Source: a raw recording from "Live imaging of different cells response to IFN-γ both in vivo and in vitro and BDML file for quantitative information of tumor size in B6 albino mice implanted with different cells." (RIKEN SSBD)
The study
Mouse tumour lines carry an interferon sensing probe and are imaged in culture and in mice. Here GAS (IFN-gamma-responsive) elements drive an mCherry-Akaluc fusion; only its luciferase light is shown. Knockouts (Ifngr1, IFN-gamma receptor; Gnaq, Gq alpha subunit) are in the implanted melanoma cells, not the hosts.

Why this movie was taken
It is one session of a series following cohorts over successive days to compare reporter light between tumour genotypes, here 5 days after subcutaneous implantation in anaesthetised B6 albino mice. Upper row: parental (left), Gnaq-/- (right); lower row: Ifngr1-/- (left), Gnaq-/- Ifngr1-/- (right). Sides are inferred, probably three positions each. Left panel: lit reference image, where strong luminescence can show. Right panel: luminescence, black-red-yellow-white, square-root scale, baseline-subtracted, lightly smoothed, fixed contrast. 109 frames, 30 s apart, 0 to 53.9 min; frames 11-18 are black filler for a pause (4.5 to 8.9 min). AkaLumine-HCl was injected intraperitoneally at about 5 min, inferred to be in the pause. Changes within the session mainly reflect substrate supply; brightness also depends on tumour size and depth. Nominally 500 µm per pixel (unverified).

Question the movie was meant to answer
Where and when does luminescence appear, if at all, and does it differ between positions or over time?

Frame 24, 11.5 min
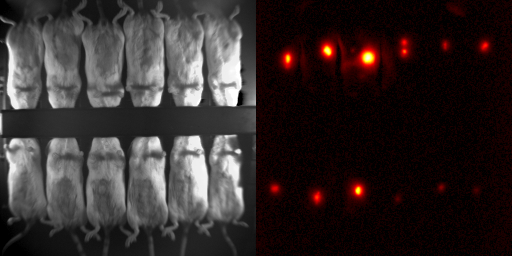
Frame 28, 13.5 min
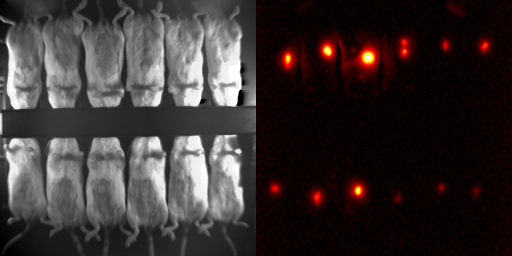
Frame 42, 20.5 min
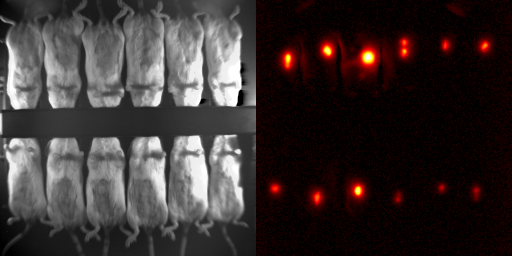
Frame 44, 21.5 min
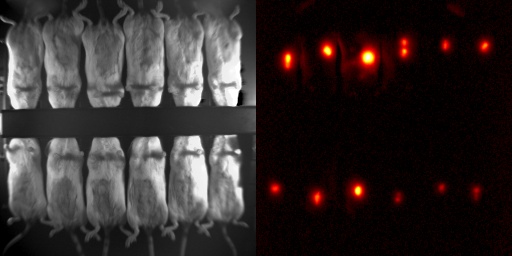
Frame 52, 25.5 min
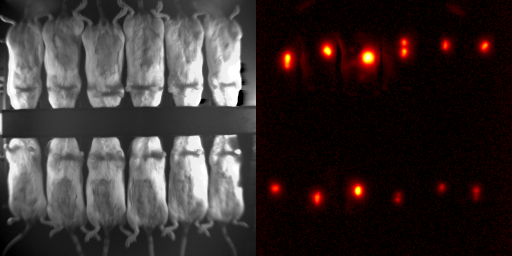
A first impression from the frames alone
Double-knockout tumours are dimmer than the two single losses would predict by multiplication. Earlier measurements at the end give parental tumours about a twofold lead over Gnaq-/- and about twofold over Ifngr1-/-, but about fourteenfold over double knockouts. Independent multiplicative effects would predict about fourfold. The double knockouts were also much the dimmest in the other day-5 cohort, where Gnaq-/- alone was about as bright as parental. Inference: Gq loss may matter mainly when the interferon-gamma receptor is absent, by lowering receptor-independent reporter expression, tumour growth or survival. A clone-specific weak reporter or low engraftment is an ordinary alternative. The ratio is time-dependent and groups contain about three animals.

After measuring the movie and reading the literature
Double-knockout tumours are dim; extra loss unproven here
Melanomas lacking both Gq and the interferon-gamma receptor glowed less than every Gq-only knockout tumour in six of six sessions (two groups of mice), but light clearly lower than the two single losses predict was seen in only one of the two groups, not the one in this movie, and the source paper already reports and discusses the dim double knockouts.

The light from these tumours reflects living cells, reporter per cell and substrate supply. The tests that would separate them (cell counts, reference fluorescence, independent clones, Gnaq re-expression) cannot be run on these movies, so cause stays open.

What is seen first. Double knockouts were dimmer than every Gnaq-/- tumour in 18 of 18 measurements over six sessions, and than all nine other tumours in 15 of 18 at peak and 14 of 18 at the end. These are two cohorts of mice imaged repeatedly, not six replicates.

Whether they are dimmer than multiplication predicts is less secure. In this movie the end figures reproduce: 2.0x, 2.2x and 14.9x, against 4.5x expected. The 3.3x excess has an interval of 0.84-13, and at peak, the authors' own measure, it is 1.5x (0.38-6.1). It rises late as parental tumours fade and Gnaq-/- tumours do not. May day 4 shows none at peak, 0.8-1.0x. Yet three mice per group would detect a true 3.3x excess only 41% of the time. So May neither establishes nor excludes it. May day 3 is significant only at the end.

July differs: 16x at day 2 and 59x at day 5 by peak, both intervals far above 1. At July day 2 neither single knockout is dimmed, yet the double is 11.8x down; May day 3 is a milder version, 3.2x. Missing interferon-gamma signal alone does not predict that. The July/May difference at day 5 is 39-fold (7-203), suggesting the state or engraftment of the implanted cells. Against a fixed reporter defect, the gap to Ifngr1-/- widens with days in July and mostly in May; growth, clearance or silencing would fit.

Processing is an unlikely source. Scale was undone, empty tissue is dark, and clipping is absent from the last frames. Choice of time window does change the ratio.

The source paper, PMC10511040, was found and opened. It plots these genotypes from day 3 to 7, reports Gnaq-/- markedly above double knockout, and asks why Ifngr1-/- exceeds double knockout in per-cell GAS activity, proposing other cytokines. It also reports lower reference protein in double knockouts at day 7, although this was equalised by sorting before injection.

My reading is a real dimness of double knockouts, with an additional loss shown in one of two cohorts, most likely from reporter expression or living-cell number. A Gq-by-receptor interaction is not excluded. Only the multiplicative framing and day-2 timing add to print.

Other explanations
Causes can overlap, so the percentages do not sum to 100.

1. Sampling error and choice of time point, for this May excess only (about 55%). For: 4 of 4 May peak intervals include 1; end-only dependence. Against: 3 of 4 May point estimates exceed 1; low power (41%); it cannot explain July.

2. Interaction: Gq loss lowers receptor-independent GAS-driven expression (about 15%). For: the flow-cytometry ratio in the paper and its proposal of cytokines other than IFN-gamma. Against: no excess at May day 4; large cohort difference; independent clones and re-expression untested.

3. Immune clearance, slower growth or poor engraftment of double knockouts (about 30%; overlaps the best explanation). For: widening gap, and Gq loss is reported to give a tumour-killing environment. Against: 11.8x already at July day 2, though poor early engraftment would fit. Tumour volumes (Fig. 4B) not visible to me.

4. Substrate delivery (about 5% as main cause). For: in May day 5, half-peak is reached at 17.5/13/17.5 min in double knockouts, 11 min in parental, and the excess moves with time. Against: double knockouts remain the dimmest group by mean at peak, time-mean and end in all six sessions.

5. Layout error (about 5%). The inferred lower-right group is consistently dim and the paper puts double knockout markedly below Gnaq-/-; layout is still inferred.

6. Display or background (under 5%). Clipping and empty-tissue controls; background tested only in the two day-5 movies.

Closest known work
Nearest, opened: PMC10511040. Same cells, reporter and assay; reports double knockout far below Gnaq-/-, and Ifngr1-/- above double knockout in per-cell ratio. Left as additional here: the multiplicative comparison, its failure to reach significance in May, and the early (July day 2) deficit; the plot described starts at day 3.
PMC4597191, opened in selected passages: COX-2 loss in BrafV600E melanoma raises IFN-gamma and interferon-stimulated genes at day 4; shares the PGE2 arm, no Gnaq, Ifngr1 or luciferase interaction in the passages read.
Konishi et al. 2021, cited in PMC10511040 for Gnaq-/- cells: not found in three searches, not opened.
PMC7772804, not opened, abstract only: tumour PGE2 acts on NK cells; background.

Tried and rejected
- Aperture size: end excess stable, but significance is not.
- Colour map: matplotlib 'hot' fitted imperfectly; an equal-thirds ramp fitted within 1 level, so the channel sum was used.
- Clipping: present in all six movies near peak (21-48 frames, up to 12 pixels), none in the last five frames. In May day 5 it hits a parental tumour, biasing peak excess upward; in July days 2 and 5 a Gnaq-/- tumour, biasing it downward.
- Smoothing, baseline subtraction and 8-bit square-root display were applied before archiving; raw counts are unavailable, so their effect on the faintest tumours is untested. They are unlikely to create fold differences this large (inference).
- Averaging: arithmetic and log means agree on direction except May day 4 peak (1.00 against 0.82). Excerpting matters: last frames give about twice the peak excess in May day 5, but less than peak in July day 5 (34 against 59).
- My first filing said the cohorts differ "10-fold or more"; corrected to 39x at day 5 and 5x early.
- Extra literature search on residual GAS activity: no match.

